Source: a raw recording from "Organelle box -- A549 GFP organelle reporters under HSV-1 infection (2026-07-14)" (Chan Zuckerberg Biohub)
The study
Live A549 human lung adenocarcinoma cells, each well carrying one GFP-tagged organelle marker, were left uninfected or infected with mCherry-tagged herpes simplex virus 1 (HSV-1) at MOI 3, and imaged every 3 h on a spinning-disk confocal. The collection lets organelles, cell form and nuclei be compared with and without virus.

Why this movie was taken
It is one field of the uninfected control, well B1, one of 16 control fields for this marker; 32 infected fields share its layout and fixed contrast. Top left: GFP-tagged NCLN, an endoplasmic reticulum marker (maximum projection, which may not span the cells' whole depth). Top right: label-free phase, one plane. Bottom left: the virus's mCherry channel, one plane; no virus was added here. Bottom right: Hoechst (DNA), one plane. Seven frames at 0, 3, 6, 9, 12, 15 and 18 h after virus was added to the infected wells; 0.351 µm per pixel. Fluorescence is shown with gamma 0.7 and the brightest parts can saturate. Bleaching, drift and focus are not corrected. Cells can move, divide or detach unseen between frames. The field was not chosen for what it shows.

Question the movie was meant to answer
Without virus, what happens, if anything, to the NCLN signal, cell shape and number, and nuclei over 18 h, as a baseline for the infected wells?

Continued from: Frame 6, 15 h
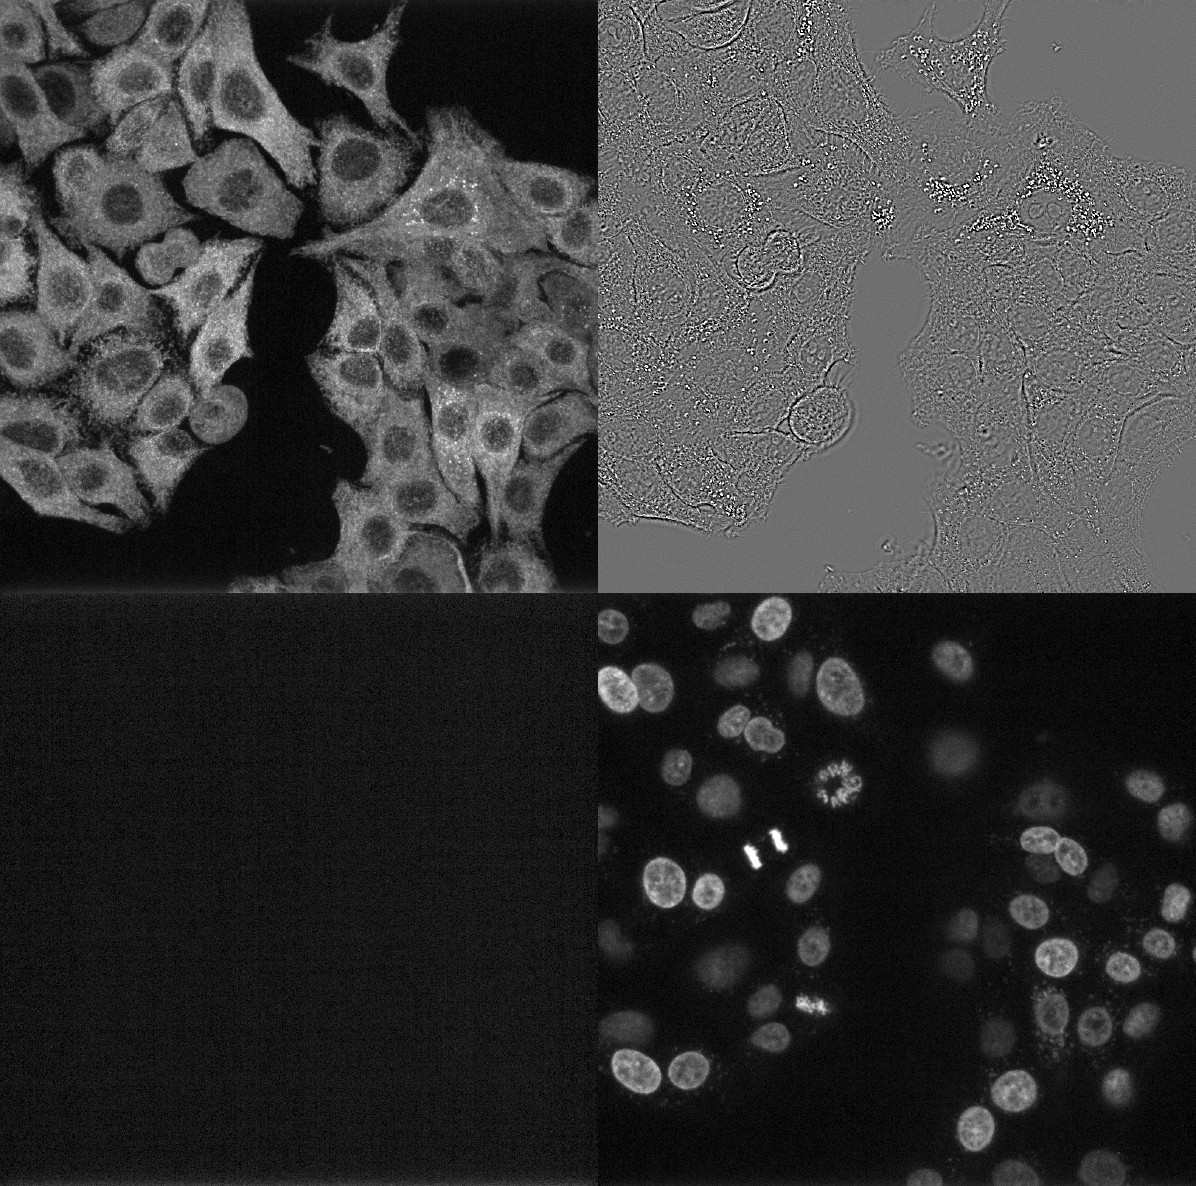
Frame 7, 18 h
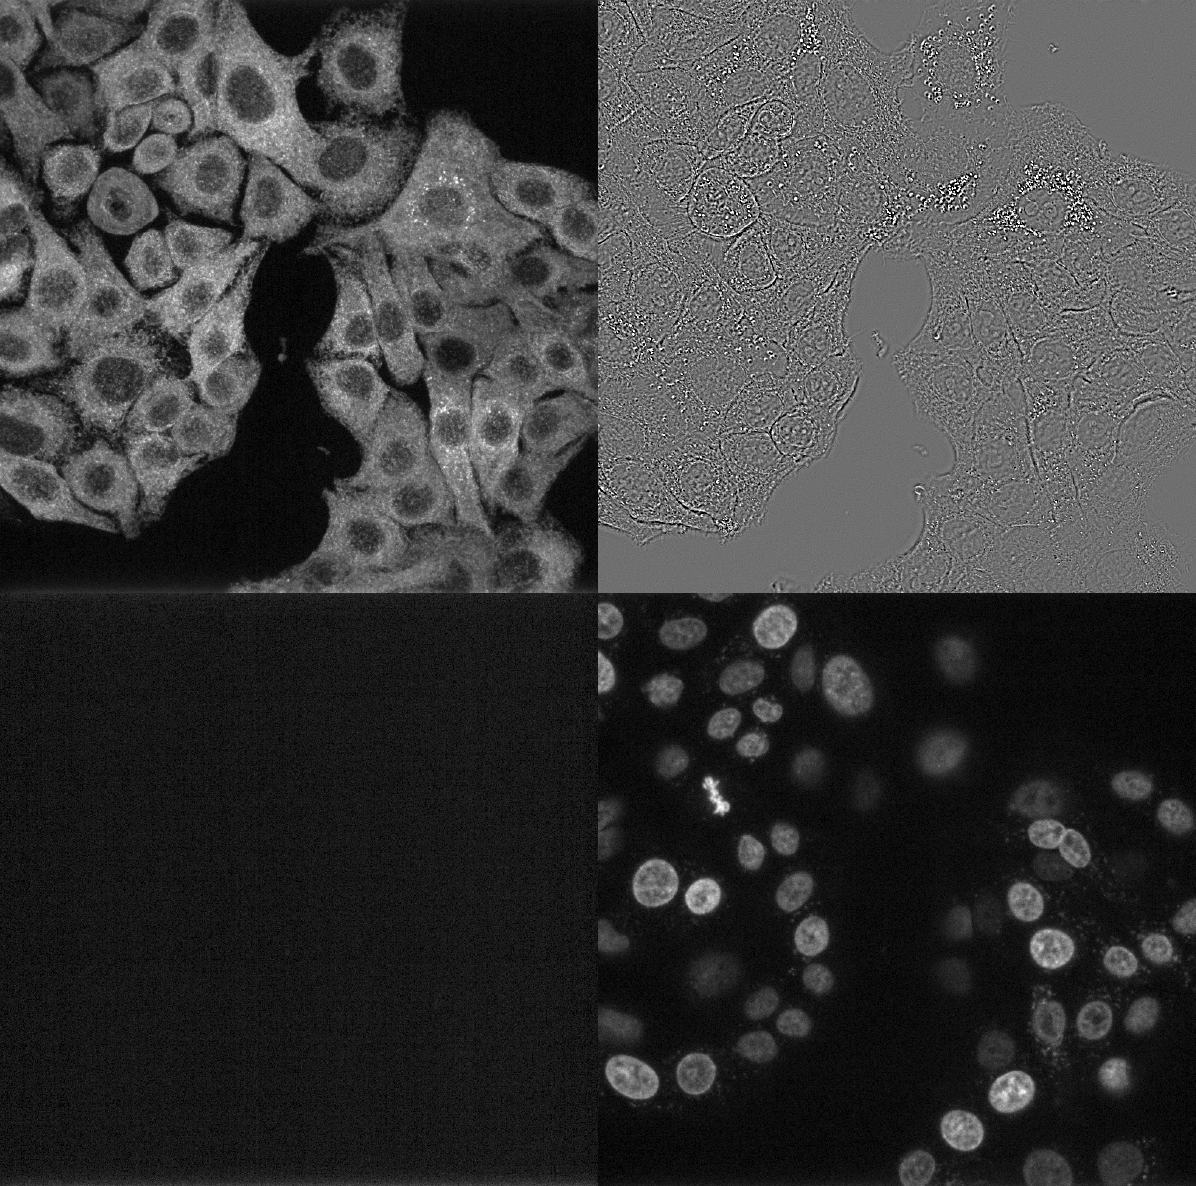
All three left-island cells caught in mitosis at 15 h have completed division. Each is replaced by two cells with separate interphase nuclei: the furrowed anaphase cell, whose daughters show no chromatin strand between them now, the rounded cell at the gap and the ring-chromosome cell. The last outcome supports the prometaphase call. NCLN surrounds every daughter nucleus, so ER was inherited again. A neighbour that was flat with one large nucleus has now rounded around a ragged chromosome bar, probably in late prometaphase or metaphase. Two small rounded cells above it replace the one cell with a two-lobed nucleus and are probably daughters of another, unseen division; one of their nuclei is again two-lobed.

The spindle cell has lost its long processes and flattened into a broad cell; its nucleus is dimmer, perhaps through spreading or focus. The formerly pointed nuclei still touch, leaving their link unresolved.

NCLN stays cytoplasmic, with puncta still around the large gap cell's nucleus, and no cell carries mCherry. Over 18 h cells expand from about 66% to 82% of the field in phase. Mean NCLN over cell area falls by about 25%, mostly by 6 h, while the summed signal changes by only 3%. Uninfected cells thus divide, migrate and spread with a thinner ER signal but no collapse of it, so rounding, small paired nuclei or modest dimming alone need not signal infection.

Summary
Uninfected A549 islands grow by division, migration and spreading, while the NCLN-tagged ER stays cytoplasmic and passes to daughters. At 0 h the cells mix broad, apposed and spindle forms, and one holds condensed chromosomes; by 3 h it has most likely divided. Between 3 and 6 h migration dominates: the gap spindle cell sends a branched front into open ground, and thin lamellae join the islands across the upper gap by 6 h. At 9 h a lower-edge cell rounds up with a metaphase plate and retraction fibres; two flattened daughters replace it by 12 h. Two prophase-like nuclei at 12 h, one per island, give pairs by 15 h. At 15 h the left island holds three mitoses: prometaphase, late prometaphase or metaphase, and late anaphase with a cleavage furrow. All three have yielded paired interphase nuclei by 18 h, when another cell there is in mitosis. NCLN surrounds the daughter nuclei, consistent with ER partitioning and respreading. By 18 h the spindle cell has become broad.

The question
Without virus, NCLN keeps its cytoplasmic, nucleus-excluding pattern, though puncta vary. Its mean over cell area falls by about 25%, mostly by 6 h, while cell cover in phase rises from 66% to 82% and the summed signal stays within about 9% of its start. Spreading and sharing between daughters could explain much of this; bleaching, uncorrected, may add. Cells move and reshape, rounding for mitosis and reflattening. Visible nuclei rise from 45 at 0 h to 60 at 18 h, and about 15 divisions account for the rise, though cells also cross the field edge. Most nuclei remain smooth interphase ovals, and no cell clearly dies. Three other control fields also gain nuclei and lose 19–27% of mean NCLN between 3 and 18 h, against 17% here, so modest dimming is part of the baseline. One infected field shows far more: mean NCLN falls by 46% over those hours, detected cell area nearly halves, and many nuclei become Hoechst-edged rings. The movie answers clearly for pattern and division (9, 15 and 18 h), only partly for why signal falls. The remaining controls are needed for a full baseline.

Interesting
1. Two right-island nuclei, probably sisters, draw from 24 µm apart at 3 h to 11 µm at 18 h. They point at each other at 6 h, meet in a narrow Hoechst-positive neck at 9 h and touch as ovals at 15–18 h. A faint Hoechst strand in the 15 h anaphase hints that segregation can be imperfect in these cells. A chromatin bridge, incomplete cytokinesis or simple crowding could explain the pair. Confidence is low. Membrane and lamin markers, with 3D imaging every few minutes, would separate these.

2. In the large gap-bordering cell, NCLN puncta are scattered at 0 h, with about half within 14 µm of the nucleus's centre; by 18 h nearly 90% are, alongside phase-dense granules. Puncta also become fewer, so the outlying ones may have moved in or faded. The change in distribution is fairly certain, its identity is not: lysosomes holding tagged ER protein, ER clusters or autofluorescence are possible. LAMP1 co-imaging, untagged cells and blocked lysosomal degradation would test this.

3. Four left-island divisions finish between 15 and 18 h and none in the right island, where three finished between 6 and 9 h. Related cells may share cycle timing, or local spreading may promote entry, but chance is plausible. Confidence is low. Lineage tracking with a FUCCI reporter, compared with randomised division positions and times across controls, would test it.

